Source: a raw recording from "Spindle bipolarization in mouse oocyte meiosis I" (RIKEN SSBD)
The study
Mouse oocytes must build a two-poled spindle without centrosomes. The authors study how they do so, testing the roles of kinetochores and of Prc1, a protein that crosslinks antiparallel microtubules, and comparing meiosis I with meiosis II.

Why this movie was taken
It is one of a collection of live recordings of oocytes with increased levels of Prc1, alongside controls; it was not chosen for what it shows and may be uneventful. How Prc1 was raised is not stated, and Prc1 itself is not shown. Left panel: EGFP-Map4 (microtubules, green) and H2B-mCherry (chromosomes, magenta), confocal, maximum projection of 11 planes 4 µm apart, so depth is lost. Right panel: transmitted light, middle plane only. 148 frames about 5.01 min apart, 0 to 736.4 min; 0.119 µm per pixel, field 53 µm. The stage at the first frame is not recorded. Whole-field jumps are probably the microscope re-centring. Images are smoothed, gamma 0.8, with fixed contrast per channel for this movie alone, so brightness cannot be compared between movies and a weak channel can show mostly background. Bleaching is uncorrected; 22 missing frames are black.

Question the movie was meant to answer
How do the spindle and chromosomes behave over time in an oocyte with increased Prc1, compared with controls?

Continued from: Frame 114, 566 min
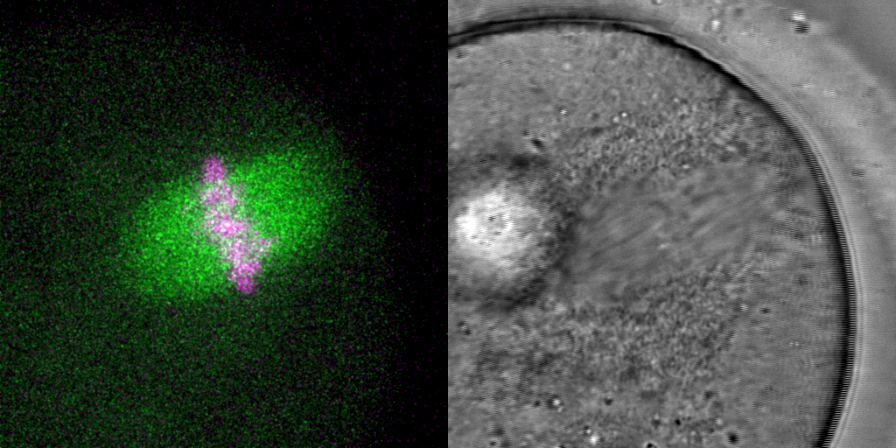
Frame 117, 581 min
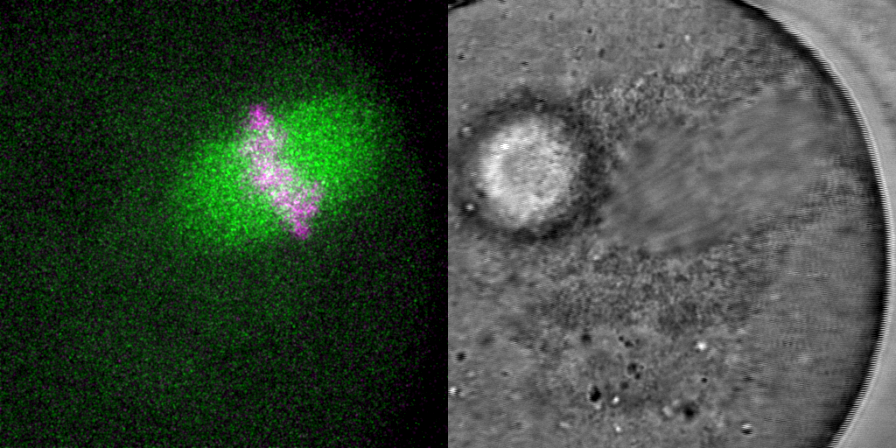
The oocyte keeps its homologues together on a metaphase-like plate, but neighbouring bivalents are now displaced in opposite directions, bending the plate rather than splitting it. By 571 min chromatin in one half of the plate bulges toward the inner pole. This persists at 576 min and flattens somewhat by 581 min. Near the opposite edge, the outer-side shoulder is reduced at 571 min, then returns, leaving a shallow S shape. These are probably small oscillations as kinetochore pulls vary between bivalents. The two displaced groups sit at different places along the plate and no gap runs between them, so this is not anaphase.

The plate turns by about 5° and the spindle by less, so the plate stays nearly perpendicular, and plate length holds near 16 µm. The plate lies about 16–17 µm from the outer cortex, at most 1 µm nearer than at 566 min, which is within the uncertainty of a changing focus. The longer approach from about 22 µm at 356 min is clearer than any step in this interval.

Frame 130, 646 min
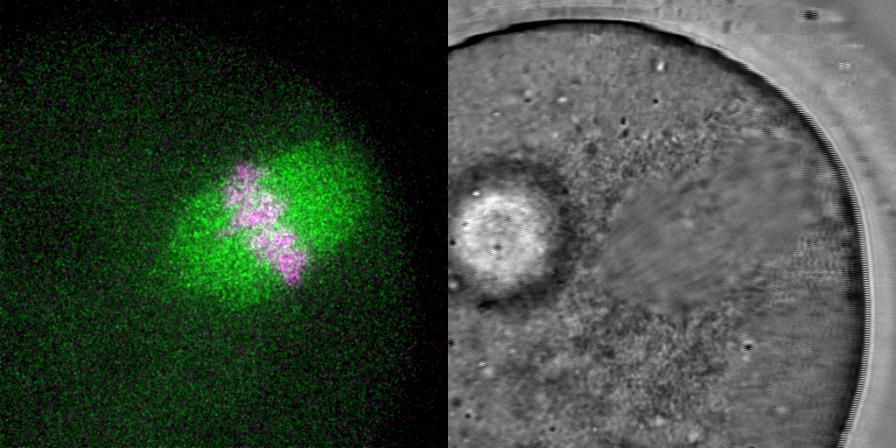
The oocyte remains in metaphase-like meiosis I about 10 hours after envelope breakdown, with local chromosome excursions that it corrects without starting anaphase. At 591 min a faint strand of chromatin extends toward the inner pole from one half of the plate. By 611 min a small body lies about 3.5 µm from the opposite plate edge, toward the outer pole. It is gone as a separate feature by 636 min, when the other edge hooks the same way, and by 646 min the plate is straighter, though still knobbly. Each excursion is one-sided and brief, so these are probably bivalents with temporarily unbalanced kinetochore pulls, although overlap in depth may hide some.

Plate and spindle turn together by roughly 5°, and both spindle halves persist. Excess Prc1 may help keep this framework. Anaphase is now about three hours later after breakdown than in a control oocyte from the same study, but one pair of cells does not show that Prc1 causes the delay. The plate is about 16 µm from the outer cortex, scarcely nearer than at 581 min, so the approach has slowed; the outer pole still stops a few micrometres short of the cortex.

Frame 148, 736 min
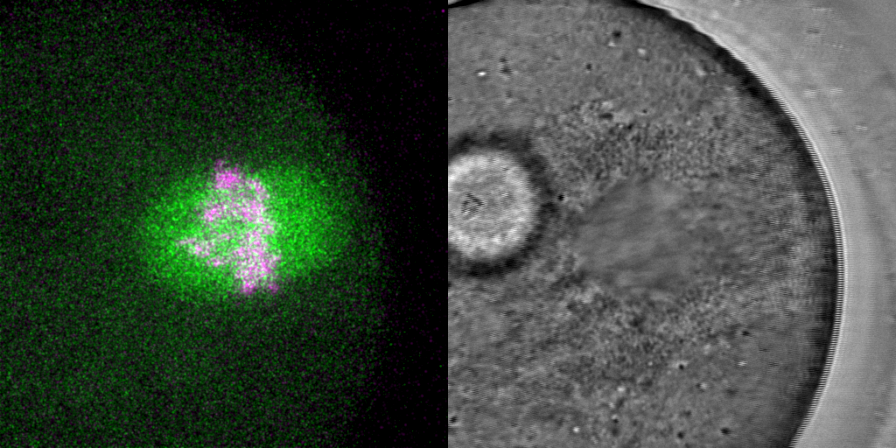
The oocyte ends the recording still in meiosis I, about 11.5 hours after envelope breakdown, with its chromosomes less compactly arranged than at 646 min. By 661 min the plate loosens and bivalents project toward the inner pole. By 721 min H2B spreads about 10–12 µm along the axis, with a paler centre and two arms on the inner side. At 736 min one arm tapers toward the inner pole, probably a bivalent stretched by kinetochore pull.

Part of this spread may be a ring-like plate seen obliquely. Map4 now spans only about 25 µm, against 28 µm at 646 min, and the striated zone is clear mainly in the inner half, as if the spindle has tilted out of plane. Its axis has also turned by roughly 20°, and the plate turned partly with it. Tilt may explain this last shortening, but the spindle had already been shortening for hours.

A compact column remains near the equator, and no two sets move steadily apart between 721 and 736 min, so this is unlikely to be anaphase. No polar body is visible, and the plate stays about 16 µm from the outer cortex, so migration stalled before the pole reached it. Extra Prc1 is thus compatible with a lasting two-ended spindle. A control oocyte entered anaphase about seven hours after breakdown and then built a second spindle, so this cell is clearly delayed, but more oocytes are needed to assign that to Prc1.

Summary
Without centrosomes, the mouse oocyte builds its meiosis I spindle by nucleating microtubules near the chromosomes, then sorting them with motors, organizing centres and crosslinkers such as Prc1. At 0 min this oocyte was in prophase, with chromatin around a large nucleolus. The envelope probably broke down at about 35–40 min. Microtubules rose sharply by 75 min, formed an elongated array without a ball phase, and became two-ended by 190 min. The spindle was longest, about 34–35 µm, near 220 min, then slowly shortened to about 28 µm by 391 min and 25 µm by 736 min, when tilt may add to the effect. Its chromosomes were less stable: most bivalents formed a rough plate by 286 min, but it repeatedly loosened and regathered (tight at 331, loose at 356, gathered at 391, forked at 421). It was generally tightest from about 411 to 646 min, apart from brief excursions. By 736 min chromatin had spread along the axis again. Homologues never visibly separated, and no polar body formed in about 11.5 hours after breakdown.

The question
This movie and one control oocyte answer it partly. Here microtubules were elongated from about 60 min, within half an hour of breakdown, became two-ended by 190 min and kept one main axis. The control kept a nearly round array about 21 µm across, with chromosomes around its rim, for over three hours after breakdown, then elongated, lengthened to about 33–34 µm, began anaphase at about seven hours and built a second spindle. So with raised Prc1 the spindle became elongated hours earlier but later shortened, its bivalents aligned substantially yet unstably (306, 391 and 556 min show stray, regathered and orderly states), and anaphase had not begun by 736 min. Premature elongation before stable attachment could link these features, which is a guess. The comparison is one cell each, Prc1 is not seen, the two cells started with different microtubule foci, and injection, imaging or maturation conditions could also delay anaphase. Projection hides chromosome movement in depth.

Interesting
1. Two Map4 foci flanked the chromatin by 25–30 min, before the nucleolus disappeared, whereas the control had several patches, mostly along one side of its nucleus, and then formed a ball. The foci may have preset the axis independently of Prc1 (low to moderate confidence). Label pericentrin, ablate one focus, and compare elongation with and without extra Prc1.

2. Bivalents kept leaving and rejoining the plate, mostly one at a time and toward one pole, even after hours of bipolarity. The excursions are clear; unstable kinetochore attachment is a moderately confident inference. The control entered anaphase within about 10 minutes of one body lying off its plate, so a single stray is not obviously enough to hold anaphase back. Track kinetochores in 3D, test cold-stable fibres, and image Mad2. Inhibiting Mps1 would test whether the checkpoint is responsible.

3. The plate approached the outer cortex slowly, from about 22 µm at 331–356 min to 19 µm at 411 min, 17 µm at 511 min and 16 µm from about 620 min, then stalled (moderate confidence; focus changes, but the fitted cell outline keeps a similar size). The control plate was about 18 µm from the cortex just before anaphase, but its longer spindle brought a pole up to the cortex; here the shorter spindle leaves its pole a few micrometres away. Measure whole oocytes in 3D, with and without formin-2 inhibition, and test whether spindle length limits cortical contact.

